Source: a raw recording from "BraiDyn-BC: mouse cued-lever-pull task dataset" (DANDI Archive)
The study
The dataset pairs wide-field calcium imaging of mouse dorsal cortex with behaviour over 15 sessions of learning to pull a lever after a tone for water. The same mice were also imaged at rest and, after training, under anaesthesia during sensory stimulation.

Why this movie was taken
It is one of many recordings, from the sensory-stimulation set, and was not chosen for what it shows. Head-fixed female mouse VG1-GC#129 (VGluT1-Cre::Ai162, 178 days old) has GCaMP6s in excitatory neurons, imaged through the intact skull; the signal is population activity, not single cells. Olfactory bulbs top, visual cortex bottom, left hemisphere left. Left panel: blue-excited fluorescence, fixed contrast. Right panel: blue minus violet dF/F (brighter = more active), against each pixel's 25th percentile in this clip, from -4.5% (black) to +15.1% (white); some blood-flow signal may remain on vessels. Each frame averages 9 raw frames (about 0.3 s); the clip is a 0 to 59.4 s excerpt. White noise: 3.9-4.9 and 34.3-35.3 s; right whisker pad stimulation: 14.1-15.1 and 42.5-43.5 s; flashing light to the left eye: 23.7-24.7 and 52.7-53.7 s. No behaviour video; spatial scale not recorded.

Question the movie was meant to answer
Does cortical activity change with each type of stimulus, where and when, and what activity occurs between stimuli?

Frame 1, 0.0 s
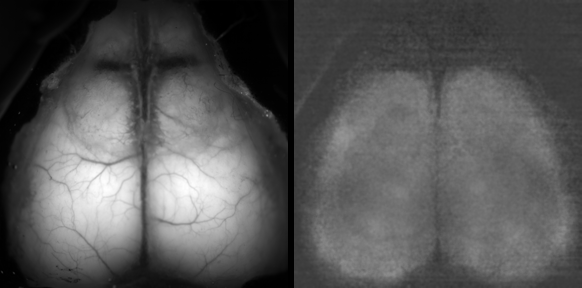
Glutamatergic neurons across both hemispheres of the dorsal cortex carry GCaMP6s here, whose fluorescence rises when spiking lets calcium into the cells. Through intact skull, each point pools light from many cell bodies, dendrites and axons. The view takes in frontal and motor cortex behind the olfactory bulbs, somatosensory cortex further back and to the side, retrosplenial cortex along the midline, and visual cortex at the rear. Haemoglobin makes the surface vessels and midline sinus dark.

Known wiring sets the expectations. Right whisker input crosses through the thalamus to left barrel cortex, left-eye input goes mainly to right visual cortex, and sound reaches auditory cortex at the lateral edges, which this view may barely catch. The mouse is anaesthetised, so early sensory responses may persist while widespread slow waves, shared through cortico-cortical and callosal connections, compete with them.

No stimulus has been given yet. Cortical activity is modest and diffuse, a few percent above the clip's low baseline and similar in both hemispheres. It is slightly higher along the anterolateral margins, especially on the left, with faint paired patches in the posterior cortex. This is probably weak spontaneous activity or the tail of an earlier wave; one frame cannot separate these.

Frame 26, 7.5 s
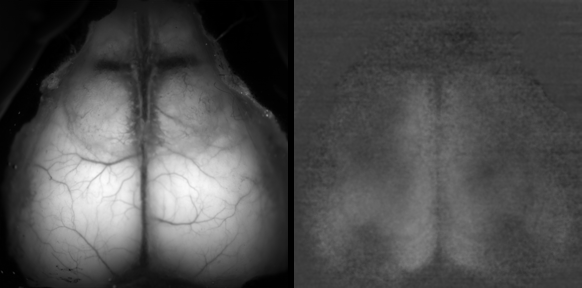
The anaesthetised cortex is switching between widespread active and quiet states, probably the Up and Down states of slow oscillation. Activity at 0.0 s fell to near baseline by 1.2 s, which favours a passing wave over steady background. Both hemispheres were broadly active at 2.4 s, before any stimulus, then nearly silent at 3.6 s except for a weak remnant in left somatosensory cortex.

White noise began at 3.9 s. By 4.2 s excitatory neurons had become active at both posterolateral edges, where auditory cortex lies, and in a right parietal or trunk somatosensory patch, while lateral visual cortex stayed silent. Activity was widespread by 4.5 s and peaked at 4.8 s, with bright posterolateral foci still standing out at 5.1 s. This order fits an auditory response that tipped a recovering network into an Up state, but one trial cannot exclude a spontaneous wave with the same start. By 6.3 s only anterolateral cortex and a small left somatosensory patch stayed mildly active.

Now, over 2 s after the sound ended and after a near-silent pause, activity follows the midline from medial frontal through retrosplenial cortex, with weaker lateral posterior patches. This different pattern is probably another spontaneous wave, led by medial networks.

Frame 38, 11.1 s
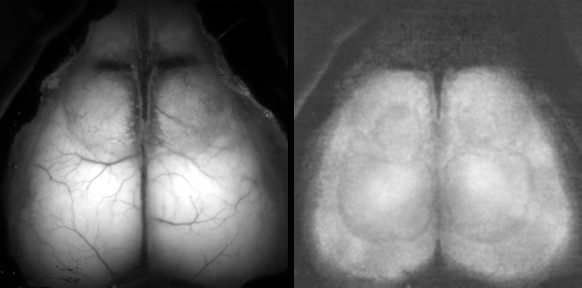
With no stimulus on, the cortex runs through two complete switches into a nearly global active state, which strengthens the case for spontaneous slow oscillation. The midline activity at 7.5 s was the leading edge of the first wave: by 8.1 s excitatory neurons across both hemispheres were active. Retrosplenial and adjacent medial parietal cortex then fell first, by 8.4–8.7 s, while frontal and lateral cortex were still high, and by 9.9 s almost everything was silent. GCaMP6s decays slowly, so spiking probably stopped earlier than the signal suggests.

A second wave starts in posterior cortex at 10.2 s and is stronger now, but its peaks are paired patches in medial parietal or hindlimb/trunk somatosensory cortex, while retrosplenial cortex is lower and has stopped rising. Each wave therefore seems to take its own route, while callosal links and shared thalamic input probably keep the hemispheres matched.

The posterolateral edges brighten at 8.1 s without sound. At 9.6–9.9 s they are among the few active sites in an otherwise quiet cortex, just before the second wave. Activity there is therefore not specific to sound, and an auditory reading of the 4.2 s rise needs a repeat.

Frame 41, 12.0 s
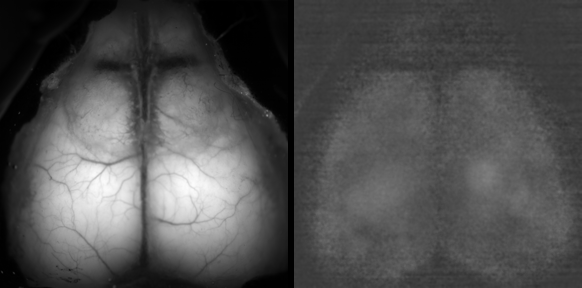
The second spontaneous wave is collapsing toward a quiet state across both hemispheres almost at once, with no stimulus on. Excitatory activity drops from strong and nearly global at 11.1 s to about a quarter of that level at 12.0 s, with frontal, lateral and visual cortex fading together rather than in a clear sweep. Retrosplenial and adjacent posterior medial cortex is again among the first areas to dim, as in the previous wave. Because GCaMP6s decays over hundreds of milliseconds, most neurons had probably stopped firing by about 11.4 s. Shared withdrawal of excitation, with potassium currents, synaptic fatigue or inhibition ending recurrent firing, could explain this, but the movie cannot separate them.

The last activity sits in a compact right parietal or somatosensory patch and a broader, fainter left somatosensory region. These neurons may fire longest, although their higher peak alone could leave more residual signal. The hemispheres therefore end the wave together, but not as exact mirror images.

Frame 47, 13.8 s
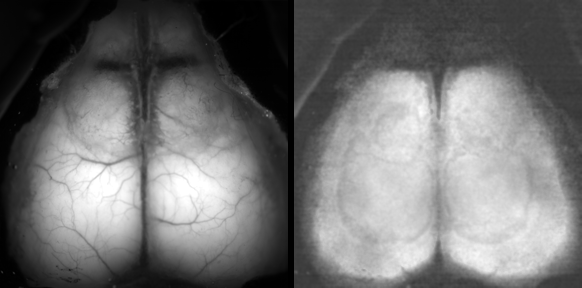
A third spontaneous Up state has swept the cortex, and this one starts at the back. From a shallow lull at 12.0–12.3 s, excitatory neurons in paired posteromedial patches, probably medial visual and adjoining posterior retrosplenial cortex, become active at 12.6 s, with faint signs at 12.3 s. By 12.9 s activity extends forward into medial and left somatosensory cortex while right frontolateral cortex lags, and by 13.2 s both hemispheres are engaged. Activity then climbs almost everywhere together to 13.8 s, the strongest and most uniform wave so far.

The spread across the cortex within about 0.6 s fits recurrent excitation passing between neighbouring areas, probably aided by long-range and thalamic links. The later rise partly reflects slow GCaMP6s build-up as firing continues. The new starting site supports variable routes.

The whisker stimulus has not begun, so it cannot be the cause. It will arrive at 14.1 s on already active cortex, where a left barrel response could be masked or blunted.

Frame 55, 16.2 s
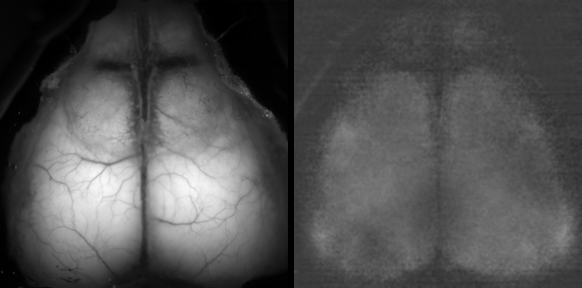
Right-whisker input (14.1–15.1 s) appears to reach left barrel cortex even though an Up state is already running. The wave was easing at 14.1 s, and at 14.4 s, as visual cortex kept falling, excitatory activity rose along left lateral somatosensory cortex, from the anterolateral margin through the expected barrel region, while right lateral somatosensory cortex changed little. The left-over-right gain there is about 2%. This early crossed rise fits thalamic whisker input, although fluctuations within a continuing wave could contribute.

By 14.7 s the whole cortex climbs again, peaking at 15.0 s in somatosensory and medial parietal patches on both sides, so callosal or thalamic links, or a spontaneous re-ignition, soon engaged the right as well. The left patch reaches further laterally and left barrel cortex stays higher than right through 15.6 s; the display saturates in parts of the peak, so the true asymmetry is uncertain.

Activity drops modestly by 15.3 s and collapses by 15.9 s, with retrosplenial cortex again dimming early. At 16.2 s weak activity outlasts the rest at both posterolateral edges and the left anterolateral margin. The edge foci thus persist without sound.

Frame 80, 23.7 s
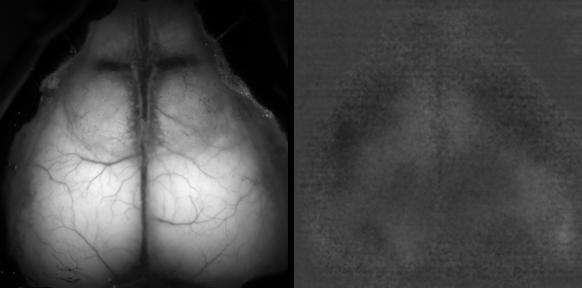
The cortex keeps cycling without stimulation, but its spontaneous active states now recruit different territories. After near-silence at 17.4 s, excitatory neurons across both hemispheres become active from 18.0 s, most strongly in medial visual and adjoining retrosplenial cortex. Most of this fades by 19.2 s, but visual cortex then re-ignites, mainly on the left at 19.5 s, and by 19.8 s both visual cortices and a midline retrosplenial strip are active while somatosensory and lateral frontal cortex are silent. A posterior network can therefore fire a wave of its own, and retrosplenial cortex is not always the first to fall quiet, as the earlier waves suggested.

After another lull at 20.7–21.0 s, a stronger bilateral wave at 22.2–22.5 s fills posterior and medial cortex but largely spares anterolateral cortex, so Up states need not be global.

The left-eye light starts now, at 23.7 s, on mostly quiet cortex, a cleaner test than the whisker trial. Right visual cortex shows no clear response yet, as expected this early with slow GCaMP6s. The faint right posterolateral focus resembles earlier stimulus-free activity.

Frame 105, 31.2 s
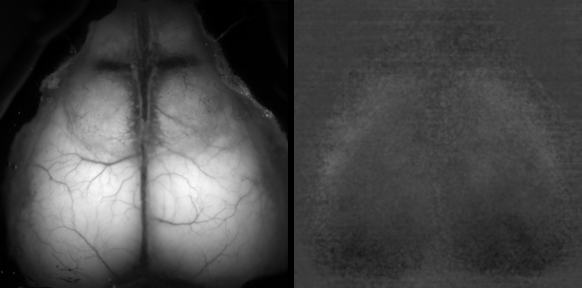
Right visual cortex, the side expected for left-eye input, becomes active first after the flash (23.7–24.7 s), making this the best candidate so far for a stimulus response. At 24.0 s excitatory activity rises there while left visual cortex barely changes and frontal cortex is still falling. The left side follows by 24.3 s, a band runs forward along the midline, and by 24.6 s the two sides are nearly equal. In other mice, light-evoked slow waves also begin in visual cortex and travel forward (PMC9722264), and callosal links or stray light could recruit the left side.

Visual activity then outlasts the stimulus. Anterolateral cortex joins from 25.2 s, and near-global activity follows at 25.8 s and again at 26.7 s, while visual foci remain prominent, peaking at 25.5 s on the left and 26.1 s on the right. This late peak, about 1 s after light-off, implies recurrent thalamocortical firing rather than direct retinal drive. Posterior waves also arose without light, so coincidence remains possible.

Visual foci linger weakly at 27.6 s, before deep silence at 28.8 s. The spontaneous wave at 30.0 s lacks the visual peaks, mildly supporting a light effect; by 31.2 s visual cortex is quietest, while anterolateral margins linger.

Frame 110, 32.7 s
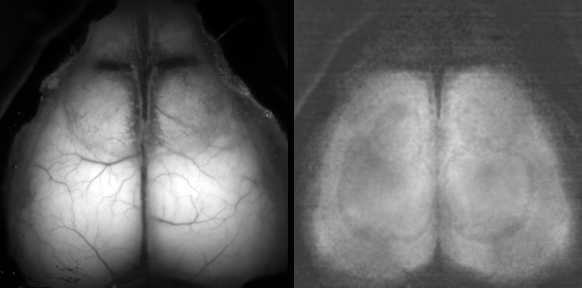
A new spontaneous Up state recruits the cortex from the midline outward, more than a second before the next noise burst (34.3 s). Excitatory neurons are nearly silent at 31.5 s, apart from a lateral remnant. At 31.8 s faint activity appears along the midline, slightly stronger in right medial frontal cortex, with a weak right lateral patch. By 32.1 s medial frontal, retrosplenial and posteromedial cortex are active in both hemispheres, while central somatosensory and lateral visual patches lag. These fill in by 32.7 s, though left somatosensory cortex, probably including barrel cortex, and left lateral visual cortex stay relatively weak.

This resembles the midline-led wave at 7.5–8.1 s, so medial networks may be a recurrent starting route, perhaps through cingulate–retrosplenial connections or shared thalamic drive. Lateral visual cortex, the most deeply quiet area beforehand, may be recovering more slowly from earlier firing, although incompletely removed blood-flow signal could also lower it.

The posterolateral edges brighten here without sound, but late, as part of the wave. Only edges that light up at the very start of activity would point to hearing.

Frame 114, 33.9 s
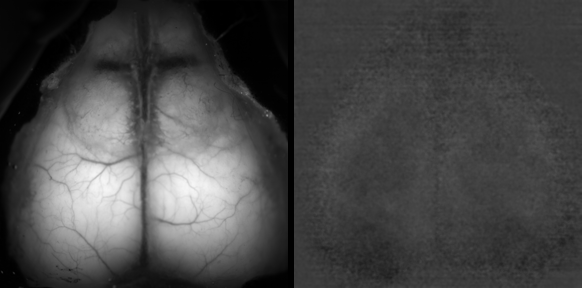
The midline-led Up state ends spontaneously, returning both hemispheres to a quiet state just before the noise burst. Posteromedial visual cortex, recruited early, is the first to decline, already falling at 32.7 s while the rest still climbs. By 33.0 s left lateral visual cortex has lost about a third of its activity, whereas medial frontal, retrosplenial and posterolateral edge cortex lose about a sixth alike and the anterolateral margins hold. Retrosplenial cortex therefore does not leave clearly ahead of its partners this time. Neurons that fired early may tire early, but the difference is small. Activity then drops nearly everywhere together by 33.3–33.6 s, consistent with recurrent firing failing across a coupled network as GCaMP6s decays.

By 33.9 s excitatory activity is close to baseline, lowest again in lateral visual cortex, especially on the left. The posterolateral foci do not outlast the wave this time.

Noise will therefore meet quiet cortex, as in the first trial. However, recently fatigued neurons may respond weakly, and since lulls here often end within about a second, another spontaneous wave could coincide with the sound.

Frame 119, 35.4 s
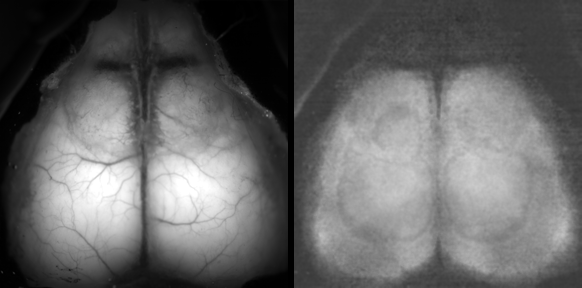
Auditory cortex is among the first sites to change as both hemispheres leave the quiet state after the noise begins (34.3 s). At 34.5 s excitatory activity rises weakly at both posterolateral edges, where auditory cortex lies, and in a right medial parietal or trunk/hindlimb somatosensory patch, while most of the cortex is still falling. By 34.8 s all three have strengthened, with a weaker left parietal partner, while lateral visual cortex stays silent. Nearly all dorsal cortex joins by 35.1 s and climbs further by 35.4 s, with peaks in medial parietal cortex and at the edges.

The same three sites led after the first noise burst, at 4.2 s. A paired auditory start fits sound reaching both hemispheres, and the parietal patch may be the most excitable part of a recovering network, tipped into firing by the sound. An auditory response that ignites an Up state is therefore likely.

It is not certain: the first rise is only about 0.6% at the edges, these edges also brightened without sound at 9.6–9.9 s, and waves here recur every few seconds. Auditory cortex also lies at the limit of this view, so part of its response may be missed.

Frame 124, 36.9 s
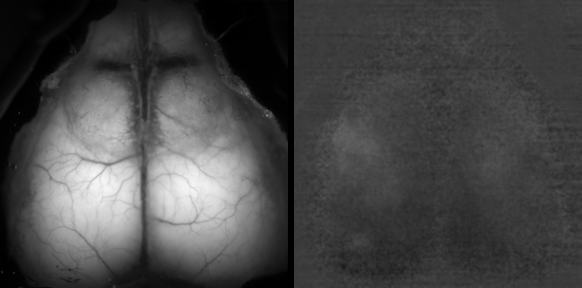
The active state that followed the noise peaks and then shuts down from the posterior midline outward. Excitatory activity is strongest at 35.7 s, just after the sound ended (35.3 s), with peaks at both posterolateral edges and the left anterolateral margin. Retrosplenial cortex is already losing activity then, while frontal and lateral cortex still climb. By 36.0 s this loss has widened into a wedge covering posteromedial cortex on both sides, and by 36.6 s nearly everything is quiet. Such early failure has now recurred across several waves, so retrosplenial neurons probably often leave the Up state first, perhaps through stronger adaptation or inhibition.

The posterolateral edges are prominent at the peak but fade by 36.6 s, so no separate auditory response outlasts the wave. At 36.9 s, weak activity remains in left lateral somatosensory cortex, probably near barrel cortex, with a fainter right counterpart and a small left lateral visual patch. Left somatosensory cortex has lingered after earlier waves too, without whisker input, so persistence there alone will not identify a whisker response.

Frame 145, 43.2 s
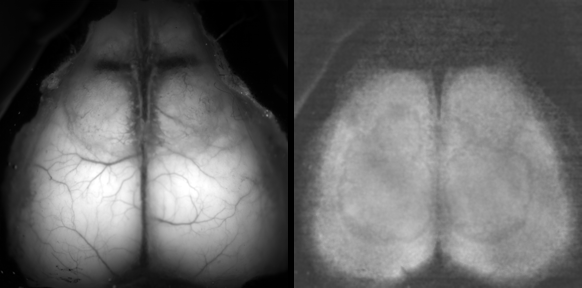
The cortex goes from its deepest quiet state so far through a spontaneous wave, then into a second wave during the right-whisker stimulus (42.5–43.5 s). Only a small left lateral somatosensory remnant survives at 37.8 s, and by 39.0 s both hemispheres are profoundly silent, staying so to 39.9 s. This probably reflects synchronous loss of recurrent firing, although blood-flow residue may deepen the dip. Recovery at 40.2 s is patchy, with paired somatosensory and medial parietal activity, stronger on the right, while visual cortex remains silent. By 41.1 s almost all cortex is active without stimulation.

Activity has mostly collapsed by 42.0 s, lasting weakly in frontal and anterolateral cortex and left posterior visual cortex. At 42.6 s, just after whisker onset, left somatosensory cortex holds steady while the right still falls. By 42.9 s both hemispheres rise, but barrel and neighbouring somatosensory cortex rises more on the left, as crossed whisker input predicts; the left lead also includes anterolateral and retrosplenial cortex. At 43.2 s activity is strong everywhere, with no isolated barrel focus. The left-first start repeats the early left rise of the first whisker trial, so whisker input probably helped trigger this wave, though coincidence cannot be excluded.

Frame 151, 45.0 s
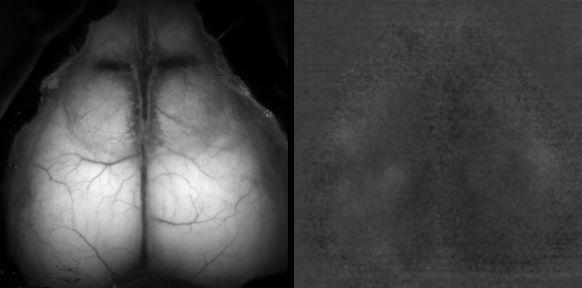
The whole-cortex active state peaks as the whisker stimulus ends (43.5 s), then fails within about a second. At the peak, excitatory neurons in left posterolateral cortex form a compact bright focus, probably in posterior barrel cortex or the adjoining lateral visual border. This left region stays brighter than its right counterpart through 44.1–44.4 s. The bias fits crossed whisker input prolonging recurrent firing, but left somatosensory cortex has also lingered without stimulation, and the left medial visual edge outlasts its surroundings too.

Retrosplenial and posteromedial neurons again withdraw first, leaving a dim wedge by 43.8 s, before the near-global collapse at 44.1–44.7 s. Both whisker trials peaked near stimulus end and collapsed soon after, suggestive of sustained drive, though two trials cannot exclude coincidence.

By 45.0 s the cortex is nearly silent. A small left medial parietal or trunk somatosensory patch stands out more clearly than at 44.7 s, either a remnant exposed by the surrounding decay or weak local re-ignition; faint activity also persists at both lateral margins.

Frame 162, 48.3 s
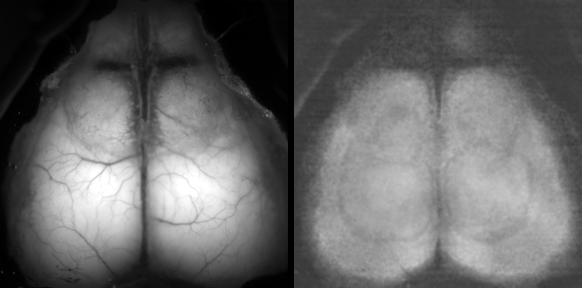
Without any stimulus, the cortex passes through deep silence and then two near-global active states in quick succession that recruit different areas. At 45.6 s only small paired medial parietal or trunk somatosensory foci stand out. The left patch noted at 45.0 s was therefore part of a bilateral pattern, more likely a remnant than the seed of a new wave, because activity returns elsewhere: by 46.2 s it runs along the midline and is strongest in posteromedial visual and adjoining retrosplenial cortex.

By 46.8 s both hemispheres are active, yet parietal cortex is relatively weak, including a dim spot near the former right focus. Activity eases by 47.1 s and is mostly gone by 47.7 s, lasting longest in posterolateral visual cortex. The next wave starts at 48.0 s in the same paired parietal–somatosensory patches and by 48.3 s is stronger than the last and still most active there. Neurons there, active late in the wave before last, were perhaps still refractory at 46.8 s and have since recovered; a different thalamic or cortical source could also explain the switch.

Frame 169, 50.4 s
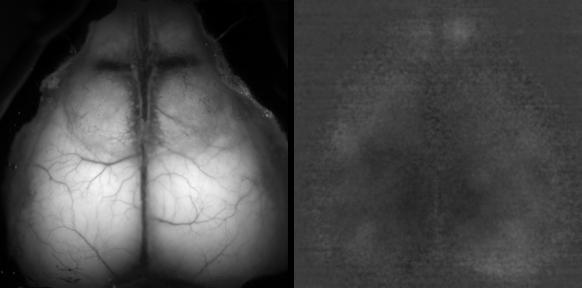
The stimulus-free active state keeps climbing after 48.3 s: excitatory activity is highest at 48.6–48.9 s, then collapses across both hemispheres. Retrosplenial cortex is already lower than its neighbours at 48.6 s. By 48.9 s it and adjoining parietal and posteromedial cortex are losing activity, while frontal cortex, the left anterolateral margin and the posterolateral edges still rise. This repeats the earlier retrosplenial-first shutdown, consistent with a local tendency to leave Up states early.

At 49.2 s paired lateral visual foci stand out as surrounding activity falls. At 49.5 s right visual cortex holds while the left drops; by 49.8 s it clearly outlasts the left, and it remains faintly visible at 50.4 s in an otherwise nearly silent cortex. Its neurons probably kept firing longer, although slow GCaMP6s decay contributes. A right visual bias can therefore arise without light, so a lasting bias alone after the 52.7 s left-eye flash will be weak evidence of a response.

The right olfactory bulb patch fluctuates only modestly through this collapse, suggesting its signal is not tightly locked to this cortical wave.

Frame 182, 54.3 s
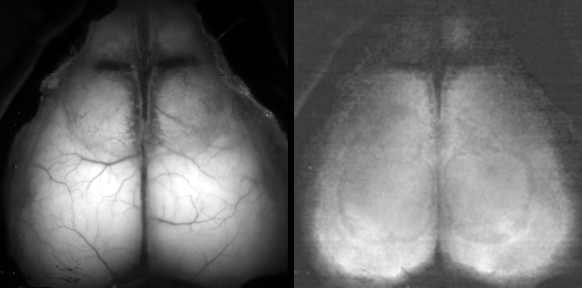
The second flash to the left eye (52.7–53.7 s) reaches cortex that has already begun a spontaneous Up state, yet right visual cortex again responds first. After deep silence at 51.0–51.9 s, excitatory neurons in paired posteromedial visual and adjoining retrosplenial cortex are active by 52.2 s, with a weak strip along the midline further forward. Light therefore cannot have started this wave, which is frontal-dominated by 52.8 s as visual cortex begins to fade.

That fading reverses soon after the light comes on. Right lateral visual cortex is already rising at 52.8 s while the left falls, and at 53.1 s visual activity jumps, about twice as much on the right as on the left. This is the side and timing expected for left-eye input, and it repeats the right-first rise after the first flash. By 53.7 s frontal and somatosensory activity has eased while visual cortex strengthens, the left catching up, with a compact right lateral focus. By 54.3 s, after light-off, most of the cortex re-activates, peaking in visual cortex on both sides.

The first flash also had a late, bilateral visual peak, so light-driven thalamic input probably sustains visual firing and helps reignite the network. Spontaneous posterior waves still make coincidence possible.

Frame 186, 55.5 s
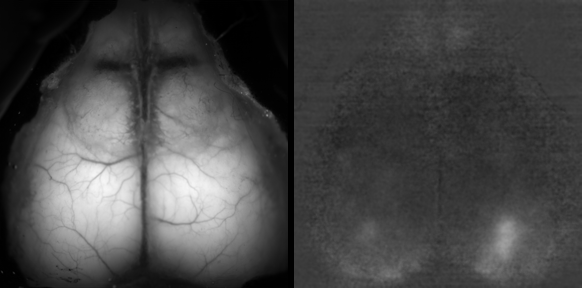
The near-global active state collapses, but right visual cortex stays active, leaving the clearest one-sided signal since the second left-eye flash. Frontal, somatosensory and retrosplenial activity fades together from 54.6 s and is near baseline by 55.2 s. Meanwhile an elongated strip of right visual cortex, already distinct at 54.6 s, holds much of its brightness through 55.2 s and dims only modestly by 55.5 s, when weaker activity also remains in a small left lateral visual patch and along the posterior margins.

Because both regions share the same slow GCaMP6s, the strip's neurons probably kept firing after their neighbours stopped. The side fits crossed left-eye input, and the left partner could reflect callosal links, which in mice concentrate near the lateral border of primary visual cortex. Yet the strip persists 1.8 s after light-off, implying recurrent firing or a delayed thalamocortical response. Right visual cortex also outlasted the left at 49.8 s without light, so the flash may have strengthened an existing local tendency.

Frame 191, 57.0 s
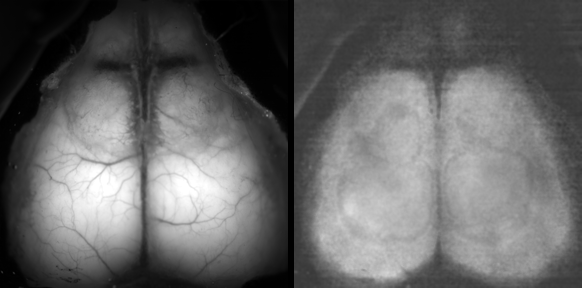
A new Up state, 2.4 s after the flash ended, starts at the back of the cortex and ends the long right visual response without obviously growing out of it. At 55.8 s the right visual strip still outlasts the otherwise silent cortex. By 56.1 s, however, excitatory neurons are broadly active across left visual and adjoining posteromedial cortex, while cortex around the strip responds more weakly. The strip was therefore probably not the seed, and its surroundings may be partly refractory, although callosal triggering cannot be excluded.

Activity reaches frontal cortex by 56.4 s and is near-global by 56.7 s, fitting fast back-to-front recruitment through cortical and thalamic links. A left lateral somatosensory patch lags, and by 57.0 s the strip no longer stands out.

A compact left posterolateral focus also brightens, much like the one at the second whisker trial's peak. Its return without whisker input means that this late focus does not by itself mark a whisker response; the left-first rises soon after whisker onset are better evidence.

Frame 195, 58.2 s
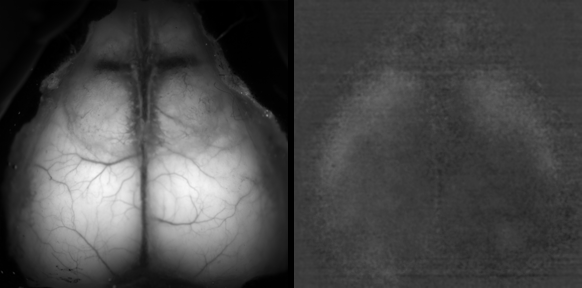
The posterior-led Up state shuts down from back to front, broadly in the order it began. At 57.3 s excitatory neurons in parietal, retrosplenial, visual and medial frontal cortex are already less active, while anterior frontal cortex stays high and both anterolateral margins still rise. By 57.6–57.9 s the posterior and central decline is nearly complete on the right, with left somatosensory cortex fading later, leaving a paired frontal-to-anterolateral arc that still glows weakly at 58.2 s. Regions recruited first may fatigue first, through potassium currents or synaptic depression. However, anterolateral cortex also lingered after earlier waves, so its neurons may simply sustain firing longer; slow GCaMP6s decay adds to the tail.

No distinct retrosplenial wedge precedes the wider fall this time, so early retrosplenial exit is common but not obligatory. The left posterolateral focus fades with its surroundings by 57.9 s. Left barrel cortex outlasts the right without whisker input, so a late left bias is not specific to whisker responses. A faint right visual patch persists in the now quiet posterior cortex, fitting a local tendency to linger there, and 4.5 s after light-off it is weak evidence of a flash response.

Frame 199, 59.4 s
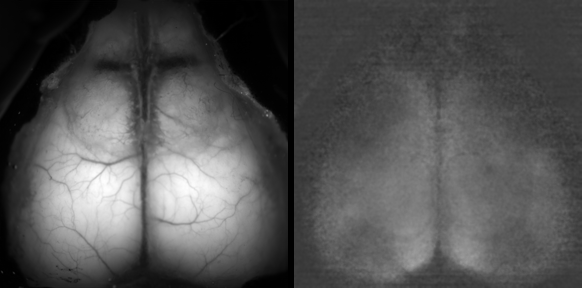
The cortex falls silent and then begins another spontaneous Up state from the back, more than 5 s after the last flash. The frontal-to-anterolateral remnant fades by 58.5 s, and both hemispheres are deeply quiet at 58.8 s, except for a faint rise at the posterior midline. By 59.1 s excitatory neurons in paired posteromedial visual and adjoining retrosplenial cortex are weakly active, with a fainter strip further forward. By 59.4 s activity reaches medial frontal, parietal and lateral posterior cortex, still peaking posteromedially.

Anterolateral cortex, the last to fall quiet, lags now, as does lateral visual cortex on both sides. Recent firing may have left anterolateral neurons refractory, though distance from the starting site could also explain their delay. The right visual patch faded beforehand and did not seed this wave.

Posteromedial starts also occurred at 12.6, 46.2 and 52.2 s, marking a favoured spontaneous route. The clip ends mid-recruitment, with the right-first visual rise after both flashes the most suggestive stimulus effect; two trials cannot fully separate it from spontaneous waves, but this last wave, like others without light, starts on both sides together.

